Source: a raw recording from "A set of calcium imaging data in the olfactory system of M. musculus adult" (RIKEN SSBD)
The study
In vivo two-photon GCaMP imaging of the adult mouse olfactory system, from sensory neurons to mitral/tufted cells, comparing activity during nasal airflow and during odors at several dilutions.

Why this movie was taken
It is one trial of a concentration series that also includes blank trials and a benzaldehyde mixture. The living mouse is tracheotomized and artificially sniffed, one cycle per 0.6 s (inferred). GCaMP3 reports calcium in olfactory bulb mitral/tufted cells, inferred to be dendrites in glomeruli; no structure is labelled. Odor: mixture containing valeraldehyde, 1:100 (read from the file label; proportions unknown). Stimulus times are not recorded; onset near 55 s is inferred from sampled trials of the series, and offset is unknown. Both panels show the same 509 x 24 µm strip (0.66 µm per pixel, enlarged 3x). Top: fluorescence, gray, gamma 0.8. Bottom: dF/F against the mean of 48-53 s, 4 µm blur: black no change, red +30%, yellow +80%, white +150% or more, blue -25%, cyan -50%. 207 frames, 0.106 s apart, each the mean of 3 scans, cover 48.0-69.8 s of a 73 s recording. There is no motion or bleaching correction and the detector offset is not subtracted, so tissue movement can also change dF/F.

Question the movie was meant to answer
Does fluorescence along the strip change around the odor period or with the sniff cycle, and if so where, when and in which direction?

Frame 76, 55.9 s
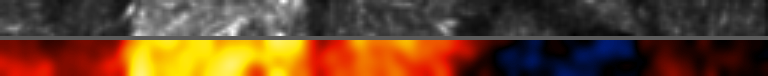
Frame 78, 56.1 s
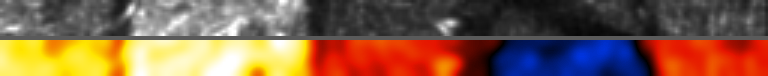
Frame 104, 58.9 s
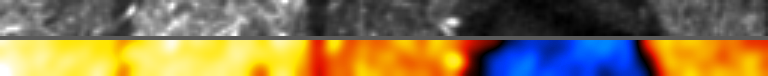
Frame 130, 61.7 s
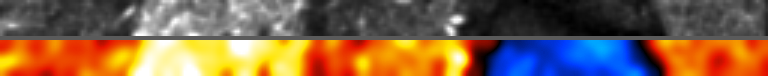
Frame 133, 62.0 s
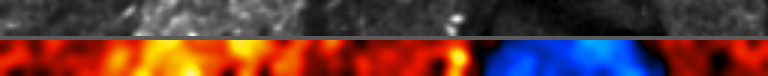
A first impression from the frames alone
A glomerulus loses both brightness and sniff rhythm, and stays silent long after odor excitation collapses. Seen: the territory falls to about 25% below its baseline by about 57 s. Its earlier pulsing nearly vanishes, and it stays low and almost flat to 69.8 s, while neighbours collapse near 62 s and the near territory resumes sniff pulses. The fall is complete before the main tissue slip. Established: interneuron GABA and reduced sensory release can both lower dendritic calcium. Inference: the loss outlives the strong neighbouring excitation, so a lasting loss of its own sensory drive, or slow inhibition that does not need that excitation, fits better than moment-to-moment lateral inhibition. Losing the airflow response as well suggests that input to this glomerulus is gated, not merely offset.

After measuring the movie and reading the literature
Strong odor leaves one glomerulus dim and unrhythmic
In one mouse, the two strong doses of an odor dimmed one smell-processing unit and erased its breath-linked pulsing until the clips ended, about 8 seconds after the main response of the other units fell; a much weaker dose did this only partly, and the pulsing largely came back.

The cause is untested: no sensory-terminal signal, odor trace, drug or trial order is available. What is seen is solid but narrow: one mouse, one territory, one trial per dose.

The far territory, about 100 µm wide and plausibly one glomerulus, pulses with the artificial sniff before odor. With the 1:100 valeraldehyde mixture it falls with a time constant near 0.5 s, almost complete by about 57 s, and stays low to 69.8 s. Raw dF/F in the colour panel is about -25 to -30%, as the reader said; the gray panel, with black level apparently subtracted, gives -53 to -59%. The rhythm's absolute amplitude falls about 14 to 50 fold, to about the noise level, without clipping in the two bright parts. The same sustained loss occurs in 2 of 2 high-dose trials. At 1:8100 it is partial, and the rhythm returns to 81-86%. Motion is an unlikely cause: the fall precedes the slip, and 1:300 repeats it in an almost still field. Averaging three scans, the excerpting and the blur cannot create it, since other territories keep rhythm in the same frames; but the clip ends at 69.8 s, so full duration is unknown.

The reader's interpretation is partly supported. Far does not recover during the minima of right and left at 62.4-62.9 s (2 of 2 high-dose trials), and in 1 of 1 benzaldehyde trial near recovers while far is still about 5x baseline. These favour lost sensory drive (about 50%). Against it, neighbours do not stay down: right rebounds to about 1.9x at 1:100, and its residual excitation ranks with far's failure to recover across three doses, as inhibition or lingering odor predicts. Near goes dim and rhythmless after its own response in only 1 of 3 valeraldehyde trials; after the two higher doses its rhythm increases. Bulbar inhibition stays at about 35%. Right also loses fractional rhythm while bright.

Two limits matter. First, brightness and rhythm may be one loss: the low-dose numbers fit an active component on a static floor, so 'gated, not merely offset' is not shown. Second, this rhythm is 18-21% before 3 of 3 valeraldehyde trials but 2-6% before the blank and benzaldehyde trials. It may be a response to residual benzaldehyde, which strongly drives this territory; valeraldehyde would then be antagonizing an odor response rather than gating airflow.

The nearest paper opened, PMC8059884, already links mitral/tufted suppression to reduced glutamate input; PMC7335155 reports antagonism in sensory neurons. What may be new is seconds-long, dose-dependent loss of rhythm, but the probable source, Iwata et al. 2017, was not readable and may plot it. The deciding test is imaging sensory terminals in the same glomerulus with a measured odor trace and interleaved blanks.

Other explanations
1. Inhibition within the bulb, lateral or slow (including presynaptic GABA-B): about 35%. For: residual excitation at right ranks with non-recovery across 3 of 3 doses; onset coincides with recruitment of left and right at about 56 s. Against: far does not rise during the minima of right and left (2 of 2 high-dose trials), though a dip of about 1 s is too short to exclude slow inhibition; excited far does not hold near down (1 of 1).

2. Focus change or tissue motion: about 3%. For: the slip in the main movie at 61.8-62.6 s; far image correlation at zero shift falls to 0.59-0.67. Against: the fall comes first; 1:300 repeats it with landmark shifts of at most 1 displayed pixel; 1:8100 recovers in place. A z-stack is not available.

3. Bleaching, clipping or display scaling: about 1%. Against: local, at odor onset, recovers at low dose, no zero pixels in farA or farB. Background does change the percentage quoted.

4. The lost rhythm was a response to residual benzaldehyde, not airflow: about 35%, overlapping with the best explanation. For: far rhythm is 18-21% before 3 of 3 valeraldehyde trials but 2-6% before the blank and benzaldehyde trials; late in the benzaldehyde trial it reaches 12-14% at a similar phase (113-115 deg, against 97-134 deg). Against: it does not decline steadily across the valeraldehyde trials in file order, if that is the recording order. Phase does not discriminate, because near has similar phases (82-117 deg).

5. Depolarization block: about 5%. For: a first rise in 4 of 6 part-trials. Against: calcium falls to a floor rather than plateaus.

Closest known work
PMC8059884 (opened): nearest. Glutamate and calcium imaged together in mitral/tufted dendrites; suppressive calcium responses nearly always come with reduced glutamate, for which adaptation, receptor-level inhibition or reduced external tufted drive are proposed. Same: suppression of ongoing activity, favouring loss of drive. Differs: the scored suppression window ends 0.5 s after odor offset. Left as new, if anything: rhythm loss lasting seconds, longer at higher dose, in one territory.

PMC7335155 (opened): widespread antagonism between odors in sensory neurons and terminals; valeraldehyde is in an odor panel. Differs: sensory neurons; no persistent rhythm loss in the passages read.

PMC11908152 (opened): suppression of mitral/tufted glomeruli grows with excitation elsewhere; modelled with interglomerular inhibition. Supports the main rival.

PMC6597857 (opened): artificial inhalation; sparse suppressed cells, detection depends on baseline activity; small post-odor transients attributed to incomplete odor clearance.

PMC13116878 (opened): airflow contributes to glomerulus-specific basal activity, allowing graded decreases.

PMC4585128 (opened): 30 s of odor reduces later responses for minutes, attributed to sensory adaptation. Differs: later odor responses, not baseline rhythm.

PMC5890244 (opened): inhibitory first-sniff responses in mitral/tufted cells of one identified glomerulus.

PMC3610170 (opened): sniff-locked population signals; nothing closer in the passages read.

Not read: Inagaki et al. 2020 (citation only), Economo et al. 2016 (citation only), Patterson et al. 2013, PMC3761593 (not in the open collection).

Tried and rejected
Repeated frames: none. Black clipping hiding the rhythm: rejected for farA and farB, no zero pixels. Preserved fractional rhythm under a detector offset: not fully testable. Absolute amplitude falls about 14 to 50 fold and gray-scale fraction from 19-20% to 1-3%, but a static floor could make loss of brightness and rhythm one event. Motion: the first registration failed with a software error; a shift search then argued against it. Measurement control: in the main movie's late windows the same fit finds 13-14% rhythm in near and 7-13% in left, but only 3-5% in right, which also loses fractional rhythm while bright. Residual benzaldehyde: phase not decisive. A further file (_9) is not in the list. Exponential fit: clean for farA (0.45-0.49 s in 3 of 3), but farB gave 1.21 and 2.20 s in two trials where it started from a pre-odor peak. My own earlier claim that 25% was an underestimate: withdrawn after a check.

